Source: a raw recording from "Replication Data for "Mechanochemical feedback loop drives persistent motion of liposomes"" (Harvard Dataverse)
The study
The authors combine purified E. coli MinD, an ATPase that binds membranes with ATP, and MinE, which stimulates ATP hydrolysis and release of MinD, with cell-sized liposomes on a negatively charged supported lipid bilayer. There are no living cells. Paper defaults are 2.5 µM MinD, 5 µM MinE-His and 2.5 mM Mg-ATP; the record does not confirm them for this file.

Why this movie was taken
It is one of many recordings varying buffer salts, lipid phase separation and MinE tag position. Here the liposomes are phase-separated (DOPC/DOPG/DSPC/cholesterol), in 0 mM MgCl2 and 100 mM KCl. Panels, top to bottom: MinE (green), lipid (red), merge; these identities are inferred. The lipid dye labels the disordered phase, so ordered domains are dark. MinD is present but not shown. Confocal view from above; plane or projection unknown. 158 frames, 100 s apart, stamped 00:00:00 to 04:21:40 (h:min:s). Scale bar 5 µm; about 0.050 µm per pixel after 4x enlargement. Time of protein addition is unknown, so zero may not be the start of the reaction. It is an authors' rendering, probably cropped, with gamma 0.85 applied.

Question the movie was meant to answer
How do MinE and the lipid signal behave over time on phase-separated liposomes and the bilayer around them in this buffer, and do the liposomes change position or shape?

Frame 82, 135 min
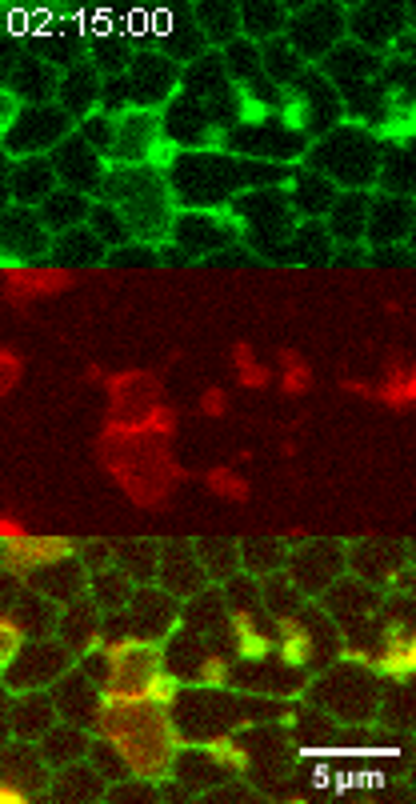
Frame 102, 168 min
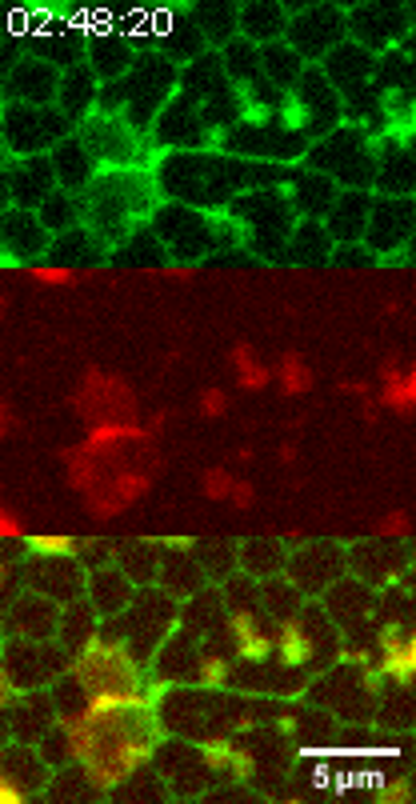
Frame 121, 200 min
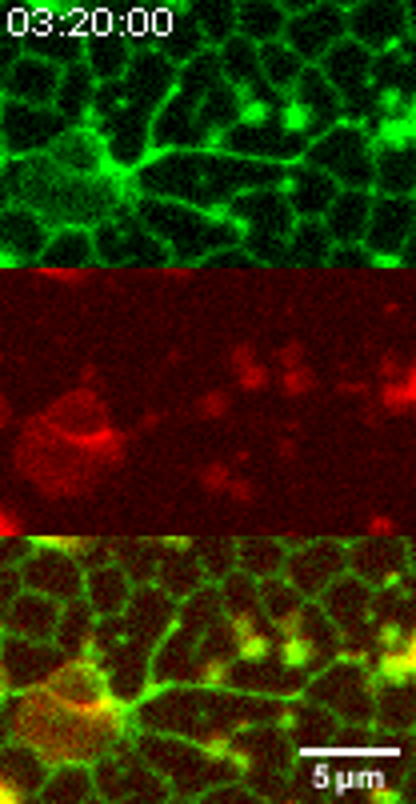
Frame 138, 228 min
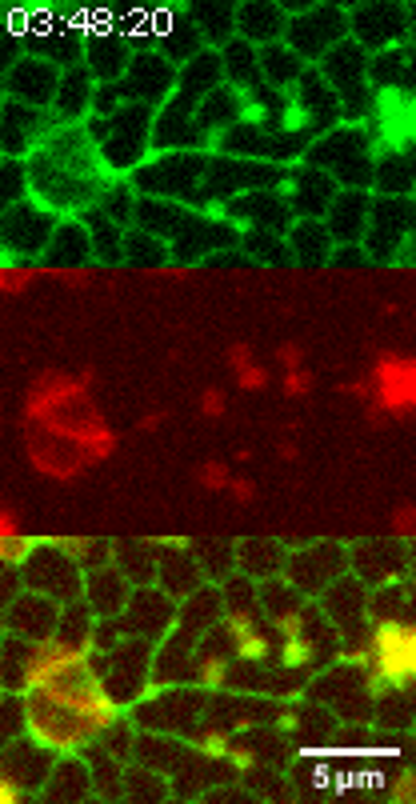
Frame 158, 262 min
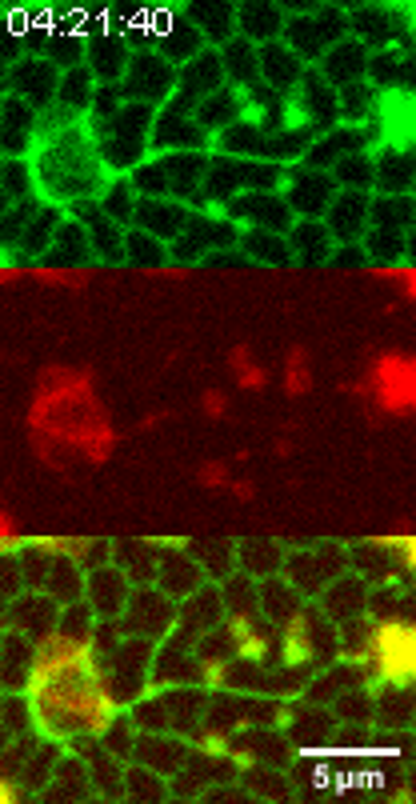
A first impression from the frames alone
Oversized MinE-poor areas appear to be subdivided: a faint spot inside is followed by a new MinE line. Frames: as the vesicles retreat, the two strands enclose a MinE-poor area several µm long, larger than the typical 2.5 µm patch. A faint small ring or dot appears inside it at about 172-208 min. From about 217 min, and more clearly at 238-262 min, a thin line crosses it from the small lipid body on the strand. A second area beside the cluster similarly goes from a faint streak to a curved line. Elsewhere the mesh coarsens and then stalls. Inference: the pattern selects a length scale from both sides, merging small patches and splitting large ones, which would explain the stall at 2.5 µm better than simple depletion of ATP or protein. A thin tether drifting in or a slight focus change could also reveal a line.

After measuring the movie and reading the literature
Large gaps in a protein mesh divide
In a cell-free mesh of the bacterial protein MinE on a membrane, gaps first merge and grow, and in three of four movies measured some later divide, mostly the larger ones; in one closely followed gap the new dividing line began as a spot at its centre.

What is missing comes first: protein turnover, MinD, ATP and true protein amount were not tested, so no cause is shown, and the source paper could not be read.

The first reader saw MinE-poor areas being subdivided by new MinE lines. The pixels confirm this fully in one area and in outline in a second. In the long area between the strand and the lower arm, the future site is dark until about frame 89. A spot brightens in place from frame 93 (about 155 min), stays compact for about 50 min, lengthens, and is nearly a complete cross-wall by frame 153. Drift and focus do not explain it. It has no lipid excess, but the lipid control is weak. The area beside the cluster goes through similar stages from about frame 65, with a small lipid excess, so a lipid seed remains possible.

When the first spot appears, its area is the largest patch measured and the spot sits at the point farthest from the walls. This suits a pattern in which the centre of a wide MinE-poor patch becomes unstable.

The reader's wider picture needs changing. In 3 of 4 segmented movies the mesh coarsens and later refines. In the main movie interior patches go 33, 17, 27, though the early fall is not clean at the strictest setting. In Fig-5 they go from 54-58 to 49, then 99. The fourth, 3838-7, stays flat, and a large patch in 3739-2 stays undivided by eye.

In Fig-5, 83% of daughters lie inside one old patch against 28% in shifted controls, so patches truly divide. By frame 47, 8 of 8 patches above 10 um2 had split, 6 of 11 between 8 and 10, and 3 of 22 below 8. Part of the overall correlation is geometric: rho is 0.80-0.81, but shifted controls average 0.55-0.58 and reach 0.79. Splits in the main movie and 3838-4 are too few to show size dependence alone.

Size alone does not set the timing: large Fig-5 patches existed earlier without splitting. MinE signal rises during refinement in the three refining movies, but it also rose in Fig-5 before splitting and in 3838-7 without refinement. The rise is therefore not sufficient, and what changes the stable patch size is open.

The nearest paper I opened, the review PMC6803595, describes Min meshes that change only slowly. What may be new is patches dividing, with larger ones dividing more often. From memory, such splitting is expected in theory. FRAP, MinD imaging and ATP replenishment would test the cause.

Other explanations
1. Fixed two-sided length selection, the first reader's version (about 20%): for it, size-ordered splits, and spots A and B starting while others still merge; against it, the net reversal in 3 of 4 segmented movies, and large patches that did not split earlier.
2. Whole-mesh change from rising MinE or bulk background, with size only a geometric bystander (about 10%): for it, shifted controls already give rho near 0.58; against it, 8/8 versus 3/22 splits and spot A starting before MinE rises in the main movie.
3. Tether, lipid fragment or vesicle mechanics (about 5% for A, about 25% for B): A grows in place with no lipid excess, but that control is weak; Fig-5 patches far from the liposome also split.
4. Pre-existing line, focus, drift or display (under 5% for A): site at the floor at f77-89, sharpness and drift stable.
5. ATP or protein depletion as driver is not separable from the main explanation: simple loss of MinE from the membrane is opposed by rising MinE; ATP decline is untested.

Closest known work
Nearest opened: PMC6803595, a review describing Glock et al. 2019 (not opened): MinDE on flat bilayers gives quasi-stationary spots, mesh, inverse spots and labyrinths with constant exchange by FRAP and only 'subtle and slow changes'. Same kind of pattern; the passages read do not give division of patches, reversal of coarsening or dependence on patch size. That is what may be left as new. It also describes Min oscillations gaining extra nodes in longer cells: a similar size rule, but oscillating and in cells.
PMC8155659 (opened): MinE-His stationary patterns that coexist or switch; no splitting in passages read.
PMC8175580 (opened): lists stationary labyrinths, spots and mesh. PMC6922632 (opened): quasi-stationary patterns with engineered MinE. PMC7986748 (opened): membrane deformation by Min.
PMC8048841 (not opened): mathematics of mass-conserved models.
From memory, untested: theory of interrupted coarsening and mesa splitting (Brauns, Weyer, Frey and colleagues), later foam-like Turing patterns; not found by three searches.

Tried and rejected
Threshold segmentation joined neighbours through weak walls and was replaced by h-minima watershed, with split counts at three depths. Watershed can pre-cut elongated areas (area A already at f111), so the line's timing rests on profiles.
Against or weak: main splits are 3-5 of 15-20 and its size correlation fails at one setting (rho 0.43, p = 0.11); 3838-4 has 3 of 18-20 splits, p = 0.09 at h=10; 3838-7 shows no refinement; the first coarsening in main is not clean at h=20, and in Fig-5 it is small (54-58 -> 49). No shared crossover size was found: Fig-5 divides about evenly at 8-10 um2, while main splits have median 6.8-8.5 um2 (13.4 at one setting) and 3838-4 6.8. MinD was not examined.
Rendering: the main movie has unknown plane or projection and gamma 0.85; Fig-5 is a smoothed mean of 2-3 planes at bilayer level. Out-of-plane lipid or protein could be projected into a patch, and gamma distorts intensities. I used 3-5 frame means, which blur onset by minutes; they cannot make the 100-minute sequence, also seen in single frames. Crops were chosen by the authors around liposomes, so they may not represent the whole bilayer.

